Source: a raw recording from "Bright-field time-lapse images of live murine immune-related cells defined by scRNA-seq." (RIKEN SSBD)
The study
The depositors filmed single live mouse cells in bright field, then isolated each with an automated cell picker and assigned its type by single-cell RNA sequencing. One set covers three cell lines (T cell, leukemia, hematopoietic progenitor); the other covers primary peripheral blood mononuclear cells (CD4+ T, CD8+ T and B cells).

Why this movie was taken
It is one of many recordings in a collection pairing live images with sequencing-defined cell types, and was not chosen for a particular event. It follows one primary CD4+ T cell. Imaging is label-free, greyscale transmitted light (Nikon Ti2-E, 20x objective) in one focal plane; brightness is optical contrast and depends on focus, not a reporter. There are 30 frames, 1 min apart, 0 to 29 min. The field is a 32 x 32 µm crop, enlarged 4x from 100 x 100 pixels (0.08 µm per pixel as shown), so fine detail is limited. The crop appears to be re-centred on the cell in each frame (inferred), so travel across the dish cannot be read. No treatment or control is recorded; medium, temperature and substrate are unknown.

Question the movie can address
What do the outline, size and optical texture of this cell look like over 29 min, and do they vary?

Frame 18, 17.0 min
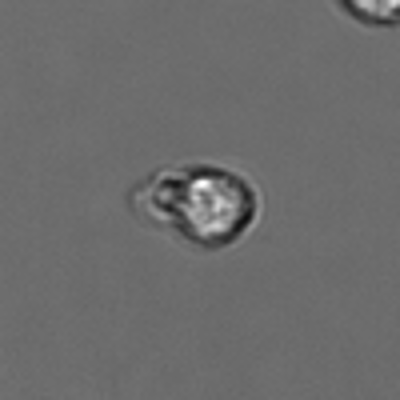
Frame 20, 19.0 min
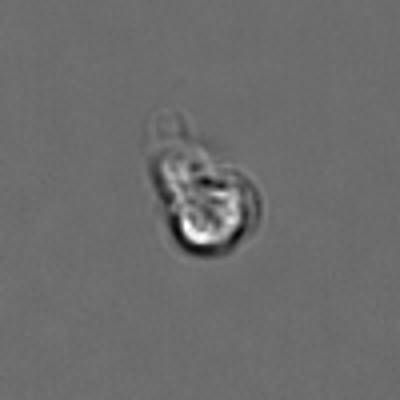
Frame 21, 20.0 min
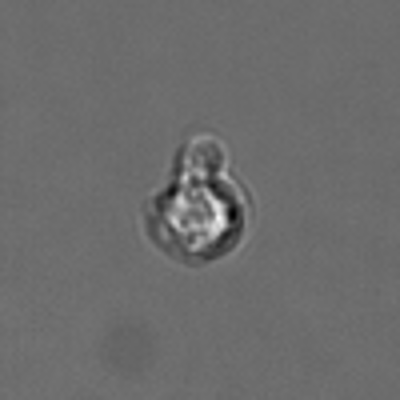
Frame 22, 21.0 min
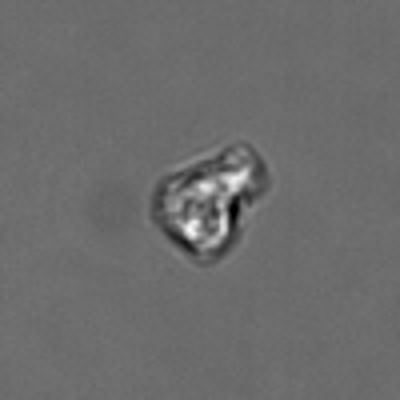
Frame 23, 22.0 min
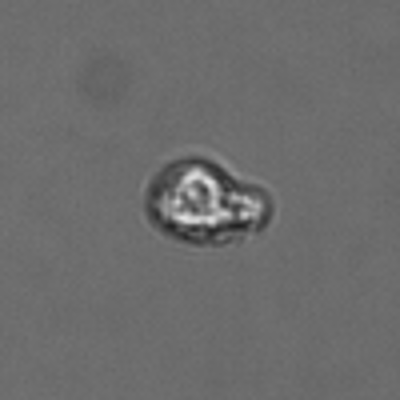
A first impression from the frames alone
Knob angle follows a sawtooth: slow turning one way, faster return the other way. The notes call this back-and-forth swinging, but the frames read in order look more regular. From 17 to 22 min the knob turns clockwise in every step, from about 165 degrees to about -5 degrees (by-eye angles, 90 degrees = straight back along the mean course). It returns about 115 degrees anticlockwise in two steps (22-24 min), turns clockwise again in four successive steps (24-28 min, about 110 to 25 degrees), and returns about 60 degrees in one step (29 min). The earlier 16-17 min change is also an anticlockwise jump. Returns therefore fall roughly 6 min apart. A persistent turning bias with a restoring pull toward the rear could give this: a contractile gait cycle, a chiral cortical flow, or a carried cell that rolls until drag or a rear tether swings it back. The mechanism is inference. There are only about two full cycles at one-minute sampling, so periodicity is suggestive only.

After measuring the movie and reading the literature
A crawling T cell's tail swings side to side
In the last 13 minutes of one film, a knob on a travelling blood T cell swings one way in small steps and back in larger ones, but this is two swings in one cell of three with tails, and the knob is probably the ordinary tail of a crawling cell.

What is missing comes first. There is no tail marker, fast film or inhibitor test, and the sawtooth is two sweeps in one of three cells with trackable tails. Mechanism is untested.

What is seen. From 17 to 29 min the knob on this CD4+ T cell takes five clockwise steps (170 to -11 deg), two back (to 106), four clockwise (to 19) and one back (to 80). Clockwise steps average 30 deg and returns 59 deg, across segmentation settings. The unequal sweep and return is unusual under a symmetric wandering model (p about 0.01), but it was picked after the fact; smoothness alone is only p=0.02-0.15 there, and step skewness p=0.08-0.09. Regular cycling is not established.

What it probably is. Travel can be recovered, because faint background pattern registers between crops. The cell moved 162 um down and 42 um right, faster once elongated (3.3, then 7.7 um/min). A neighbour stayed nearly fixed to the background in three of four steps. The knob mostly trails this motion and is best read as a uropod (inference), though in this cell its coupling to the path is not significant (p=0.07-0.09).

Comparison. Two CD8+ cells carry similar tails, which point almost opposite the preceding step (R 0.96 and 0.94; tips seeded by eye, not blind). Unseeded outline axis agrees in both; unseeded angle agrees in one only. Neither shows one-way bias, and none of 17 windows matches the main trace. The main cell's tail strays farther from the rear, 38 deg on average against 10 and 18, and reaches about 100 deg at 22 and 28 min on the same side while travel continues downward. That looseness is the one unexpected point. The other three movies have no lasting tail.

Caution. All four travelling cells head downward, including a round one (207 um), so shared flow, tilt or gradient is possible. Subtracting its drift worsens tail alignment, which argues against simple carriage without excluding it. Cropping and enlargement cannot rotate a knob; one focal plane and one-minute gaps could hide vertical motion, rolling or knob replacement.

Print. The record is silent and no paper was found. The nearest opened result is a 100 s front-rear cycle in CD8+ T cells; wind-vane and unstable uropods are also known. No one-way tail sawtooth was found in print, but one cell cannot establish it. Filming many tailed cells at 2-5 s, with path and tail together, would decide.

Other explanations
1. Carried or rolling cell swung by drag or a tether. About 15%. For: 4 of 4 travelling cells head downward, including round plate8_50 (207 um down, 48 um right), so shared flow, tilt or gradient is possible. Against: a neighbour stays nearly fixed; subtracting the round cell's mean drift worsens tail/rear alignment (mean cosine 0.67 to 0.07 here, 0.96 to 0.53 in plate2_91, 0.94 to 0.80 in plate8_88). Between-cell step sizes are uncorrelated, but simultaneous filming is unknown. The neighbour may simply be adherent. 
2. True one-way cycle (chiral flow or contractile gait). About 5%. For: unequal runs. Against: two sweeps; 0 of 17 windows in the two other tailed cells; published T-cell cycle is near 100 s and front-rear. 
3. Old knob replaced by a new one in at least one return step. About 15%, overlaps the others; not excluded at one-minute sampling. 
4. Segmentation, enlargement or cropping artefact. Under 3%. Angle is measured within each frame, so re-centring cannot turn it; 4x enlargement and fixed contrast do not rotate it; no frames were averaged or dropped per the record. A single focal plane can hide vertical motion and distort the projected angle, which remains possible.

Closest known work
Nearest opened: PMC9090490 (passages read), mouse CD8+ T cells in 3D matrix; shape oscillates about every 100 s by front-widening with uropod retraction, then extension; also a turning motif. Same: rhythmic shape change of a tailed T cell. Differs: front-rear and faster than one-minute frames resolve; no one-way tail sweep in the passages read. What would be left as new is the one-sided, unequal tail swing, seen in one cell.
PMC10651737 (passages read): reviews wind-vane uropods (Valignat 2014, cited there, not opened) and front- or rear-adherent cells under flow. Same: a tail that can turn passively. Differs: imposed flow.
PMC8058417 (passages read): detached uropods, and non-adherent T cells swimming near a surface. Differs: no angle series in the passages read.
PMC2808253 (passages read): microtubule loss gives unstable uropods and frequent turning. Differs: drug-induced.
PMC5736583 (passages read): Dictyostelium rotates clockwise at about 0.8 deg/min. Differs: organism, far slower.
PMC8595366 (abstract only): rear of strongly polarised neutrophil-like cells resists redirection.

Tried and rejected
Body rotation by polar correlation: uninformative. Common-drift subtraction: worsened alignment. Step correlation between cells as a flow test: no positive signal in the downward step (r -0.51 to 0.09), weak because simultaneity is unknown. Tail against the following rather than preceding step: weaker everywhere, not significant in the main cell (p=0.23) or plate8_88 (p=0.23 or less stringently 0.19). Averaging both steps: main p=0.11, plate8_88 p=0.018. Unseeded angle in plate8_88 failed to follow travel. Strict period test not attempted on 13 points. Searches for swinging uropods gave no direct match, which is not proof of absence.

